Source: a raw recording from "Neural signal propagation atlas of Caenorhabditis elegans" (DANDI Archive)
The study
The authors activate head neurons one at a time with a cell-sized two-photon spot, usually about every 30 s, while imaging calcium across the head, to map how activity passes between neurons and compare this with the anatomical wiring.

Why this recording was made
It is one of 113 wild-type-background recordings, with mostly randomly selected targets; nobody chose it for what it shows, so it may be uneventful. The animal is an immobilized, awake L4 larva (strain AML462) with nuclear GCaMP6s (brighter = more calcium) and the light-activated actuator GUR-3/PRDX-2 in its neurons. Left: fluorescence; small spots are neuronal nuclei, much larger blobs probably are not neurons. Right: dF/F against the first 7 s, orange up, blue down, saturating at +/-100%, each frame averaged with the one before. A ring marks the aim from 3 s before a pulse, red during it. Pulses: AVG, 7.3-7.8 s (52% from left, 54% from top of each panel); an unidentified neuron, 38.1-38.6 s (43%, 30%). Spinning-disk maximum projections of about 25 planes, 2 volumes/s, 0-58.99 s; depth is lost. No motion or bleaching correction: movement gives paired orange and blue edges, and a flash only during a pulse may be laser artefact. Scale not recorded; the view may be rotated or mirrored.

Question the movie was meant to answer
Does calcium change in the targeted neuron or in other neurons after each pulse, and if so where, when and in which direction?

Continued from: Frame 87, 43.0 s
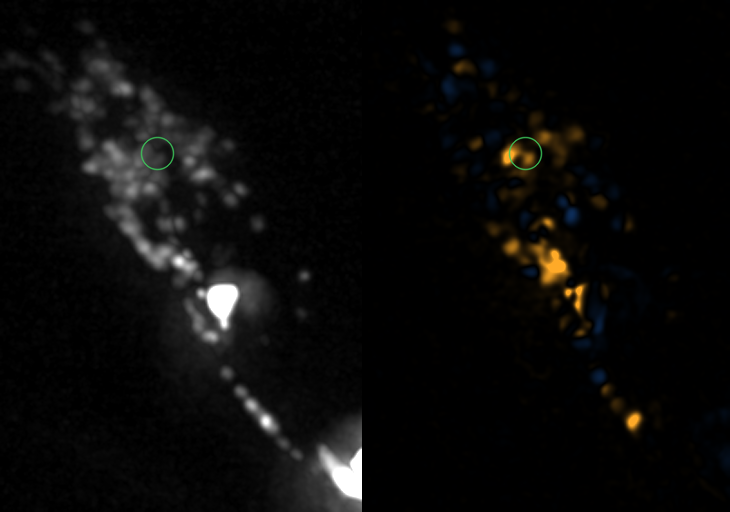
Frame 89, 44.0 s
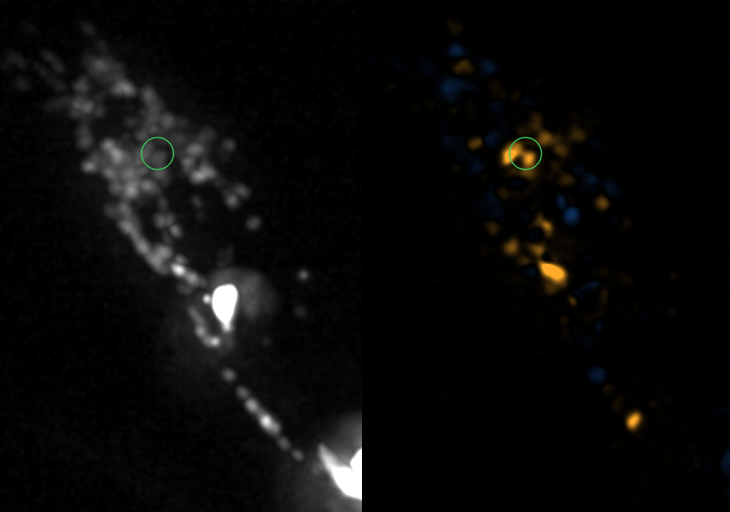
Calcium keeps rising in part of the second target's cluster as the animal's fourth twitch subsides. The spot inside the ring and the slower half of the edge spot brighten from 43.0 to 44.0 s, nearly 6 s after the pulse, while the half of the edge spot that led is already level. Movement-linked gains and losses around the large non-neuronal body remain at 43.5 s, partly through frame averaging, then largely vanish. The continued growth while the tissue settles strengthens the case for calcium entry in adjacent cells, though which is the target is still unknown.

The two neighbours that brightened before the pulse weaken slightly. A nucleus just posterior to the ring and another farther back in the ganglion look brighter after the twitch; incomplete return of the tissue could produce this, so local spread is not established. Slow GUR-3/PRDX-2 drive fits the main rise, perhaps with coupling between the cells, but a spontaneous event remains possible.

AVG's cluster settles back into one compact, saturated gain, now dominated by its later-recruited anterior nucleus, so activity there outlasts this twitch too. The anterior ganglion nucleus is only moderately raised, the probable cord motor neuron stays strong, and the compact mid-ganglion loss persists.

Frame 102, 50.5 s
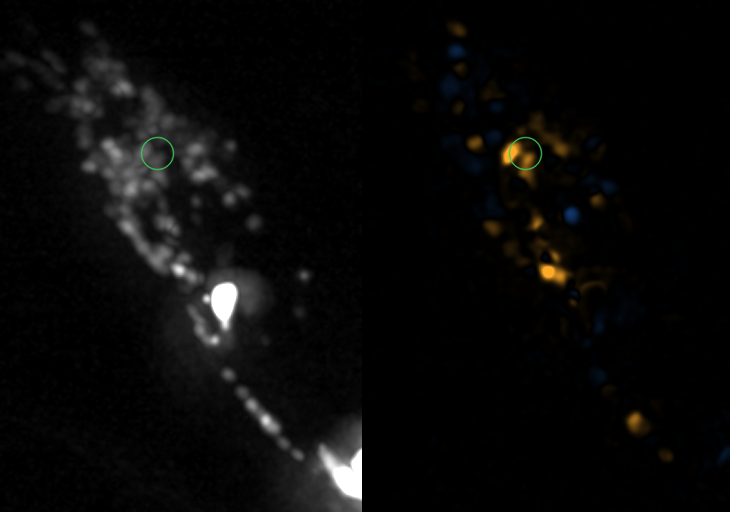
The neurons at the second target have stopped rising together, and their calcium time courses now separate. They brighten slightly until about 45-46 s, roughly 7 s after the pulse. The spot at the ring's edge then stays near saturation, while the one inside dims unevenly and is clearly weaker by 50.5 s. One-sided decay supports distinct cells, perhaps differing in drive or calcium clearance, though a small depth shift could contribute. The two neighbours that had risen before the pulse lose more than half of their gain. Two nuclei behind the ring stay brighter than before the fourth twitch, but residual displacement could explain that, so spread from this target remains unproven.

At AVG's position, the original pair continues its decline 43 s after the pulse: the posterior nucleus is back at baseline and the one inside AVG's former ring keeps only about a third of its peak gain. The later-recruited anterior nucleus still holds about three times its baseline and now supplies most of the signal. The anterior ganglion nucleus has faded to a weak gain as well.

The probable cord motor neuron weakens, recovers briefly, then weakens again as a faint gain appears at a more posterior cord nucleus; real activity or slight movement along the cord could explain this. The compact mid-ganglion decrease persists. By 50.5 s, new edges on the large body signal slight movement.

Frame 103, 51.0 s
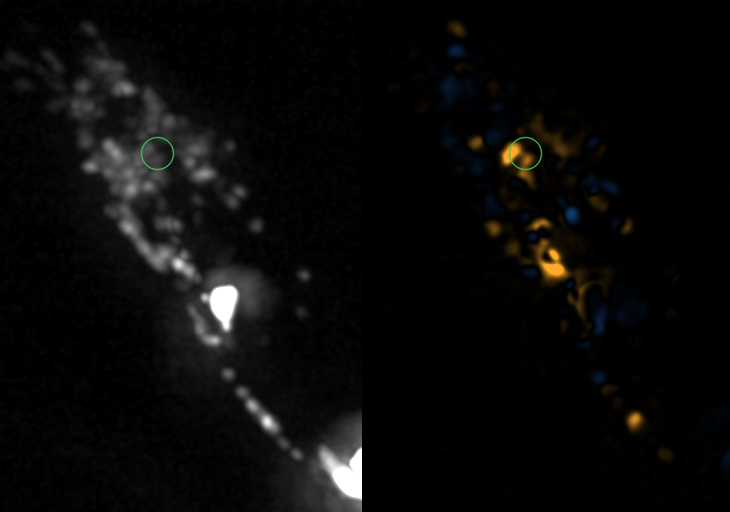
The worm's head twitches a fifth time, so most of the change around AVG's position is movement, not new activity. The large non-neuronal body shortens and broadens, and the slight movement at 50.5 s was probably the start of this. The AVG cluster shifts anteriorly and its gain wraps around a dark gap, while a nucleus in the middle of the ganglion becomes an arc with a loss beside it, both patterns expected of displaced nuclei. The anterior ganglion nucleus that was strong near 28-33 s is a separate, now faint spot. New paired edges beside an isolated nucleus at the ganglion's margin are also displacement.

The cells at the second target hardly move, so their calcium remains readable: the spot at the ring's edge stays near saturation and the inner one stays weaker, about 12 s after the pulse. The compact mid-ganglion decrease and the probable cord motor neuron's gain also persist.

The five twitches are irregularly spaced. Two come about 3 and 4.5 s after a pulse and the other three follow none closely, which fits spontaneous muscle contraction better than a consistent motor response to stimulation.

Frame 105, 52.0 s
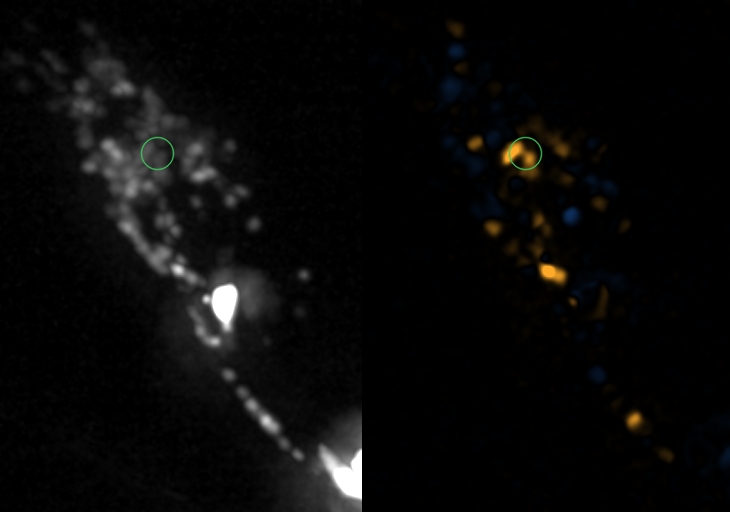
The head relaxes from its fifth twitch within about a second, and the active neurons again keep their raised calcium. The large non-neuronal body is already narrower at 51.5 s; by 52.0 s the gain wrapped around a dark gap at AVG's position has collapsed into a compact, two-lobed one, more than 44 s after the pulse. Its saturated lobe is the nucleus recruited later on the anterior side; the weaker lobe is the nucleus inside AVG's former ring, now at about twice its baseline. A weak edge on the large body suggests incomplete return.

The displaced mid-ganglion arc resolves into one or two faint spots, as expected once the tissue settles. The anterior ganglion nucleus, in its usual place, keeps only a faint gain after a gradual fall over nearly 20 s. Its calcium has thus declined along with the original pair, while the later-recruited nucleus stayed high, so these cells do not share one time course.

At the second target, the inner cell brightens slightly while the edge spot stays near saturation, so its earlier dimming may have been fluctuation or movement rather than a steady decay. The probable cord motor neuron stays raised, and the mid-ganglion decrease persists. No new neuron is convincingly recruited.

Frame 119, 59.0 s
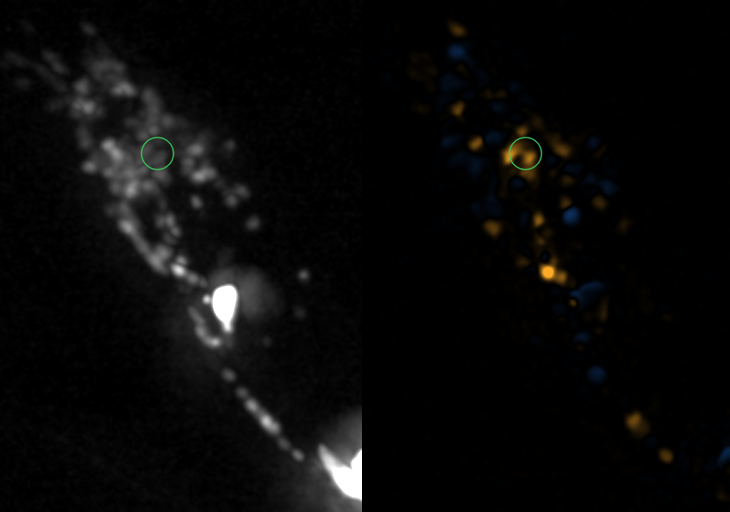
Calcium is probably starting to fall in the second target's edge spot. It stays near saturation until about 53-55 s, then dims and is clearly weaker by 59.0 s, some 20 s after the pulse. The inner cell dims less. Slow clearance or fading drive fits, but the last drop coincides with new edges on the large non-neuronal body and scattered anterior gains and losses, so slight movement contributes.

At 53.5 s the head twitches a sixth time, for about half a second, shifting the AVG cluster anteriorly and drawing the mid-ganglion nucleus into an arc again; both return by 54.0 s without new recruitment. At AVG's position the later-recruited anterior nucleus remains at about three times baseline to the end, while the nucleus inside AVG's former ring stays at about twice baseline and the posterior one is at baseline. Next to the anterior ganglion nucleus, a neighbour brightens to nearly double its baseline by about 57 s.

In the cord, the probable motor neuron dims at 55.5 and 59.0 s as the more posterior nucleus brightens, and a faint anterior spot appears at the same moments; this coordination favours small tissue shifts over alternating activity. The compact mid-ganglion decrease persists.

Overall, calcium rose near both targets within about 1.5-4 s of the pulse. Slow optogenetic drive is plausible, but one pulse per target cannot exclude spontaneous activity, and spread to other neurons remains unproven.

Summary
Head neurons in this immobilized, awake worm carry mostly graded electrical signals, and nuclear GCaMP6s reports the resulting calcium slowly. At 0 s the nuclei lie near baseline. AVG's pulse (7.3-7.8 s) gives a brief glow, probably stray light, and at 9.5-10.0 s a faint gain close to the noise. The head twitches at 10.5 s and stays deformed for about two seconds. Calcium climbs at AVG's position from about 11 s, through the twitch, to about four times baseline by 14.5 s in two adjacent neurons. These hold a plateau until about 28 s, then fall: the posterior one is at baseline by about 50 s, the one nearest the aim at about twice baseline at the end. A third neuron beside them climbs from about 18 s and stays near three times baseline to the end. An anterior ganglion nucleus rises from about 18 s, peaks near 28 s and has largely faded by 52 s. Two cord nuclei, probably motor neurons, and a few nuclei in the middle ganglia also rise, and one mid-ganglion nucleus dims. After the second pulse (38.1-38.6 s), nuclei in and beside the ring rise from 40.0 s, peak around 45-46 s and have dimmed by 59 s. Further brief twitches at 16, 29, 43, 51 and 53.5 s shift nuclei without ending this activity.

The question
The movie answers partly. Calcium increases at both targets after the light ends: at AVG's position from about 11 s (3-4 s after the pulse) and at the second target from 40.0 s (about 1.5 s after). Each rise involves at least two adjacent nuclei, so the targeted cell cannot be singled out; the nucleus nearest AVG's aim is its best candidate. The frames at 12.0-14.5 s show the first rise, and those at 42.0-44.0 s the second. Other neurons also change: a third nucleus at AVG's position, an anterior ganglion nucleus and two probable cord motor neurons increase (24.5-33 s), and a mid-ganglion nucleus decreases. Two neurons beside the second target began to rise before its pulse, so they cannot be its effect and show that spontaneous events occur here. The other changes come late and amid twitches, and no pulse was repeated, so spread from either target is unproven.

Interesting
1. Three adjacent neurons at AVG's position have different calcium time courses: two rise early and decay after about 20 s at different rates, and a third rises more slowly and persists for more than 30 s. I am fairly sure of the difference, but not of its cause: the third may be driven by the pair, hold itself in a sustained state, or follow an independent input. Identifying the cells, repeating the pulse, sham pulses and worms lacking the actuator would test it.

2. One mid-ganglion nucleus loses signal steadily from about the time of the first twitch, down about 70% by 50 s. Most other nuclei do not dim, so general bleaching is unlikely; inhibition or the end of spontaneous activity would fit, but an uncorrected depth shift is possible. Confidence is moderate. Tracking it in 3D against a calcium-insensitive nuclear marker would separate these, and identifying the cell would suggest which inputs to block.

3. The head twitches six times at irregular intervals, and the climb at AVG's position becomes clear only during the first twitch, with a faint hint before it. Motor activity might feed back onto these neurons, or simply coincide; later twitches recruit nobody clearly, so confidence in a link is low. Imaging muscle calcium alongside neurons, with and without paralysis, would test it.

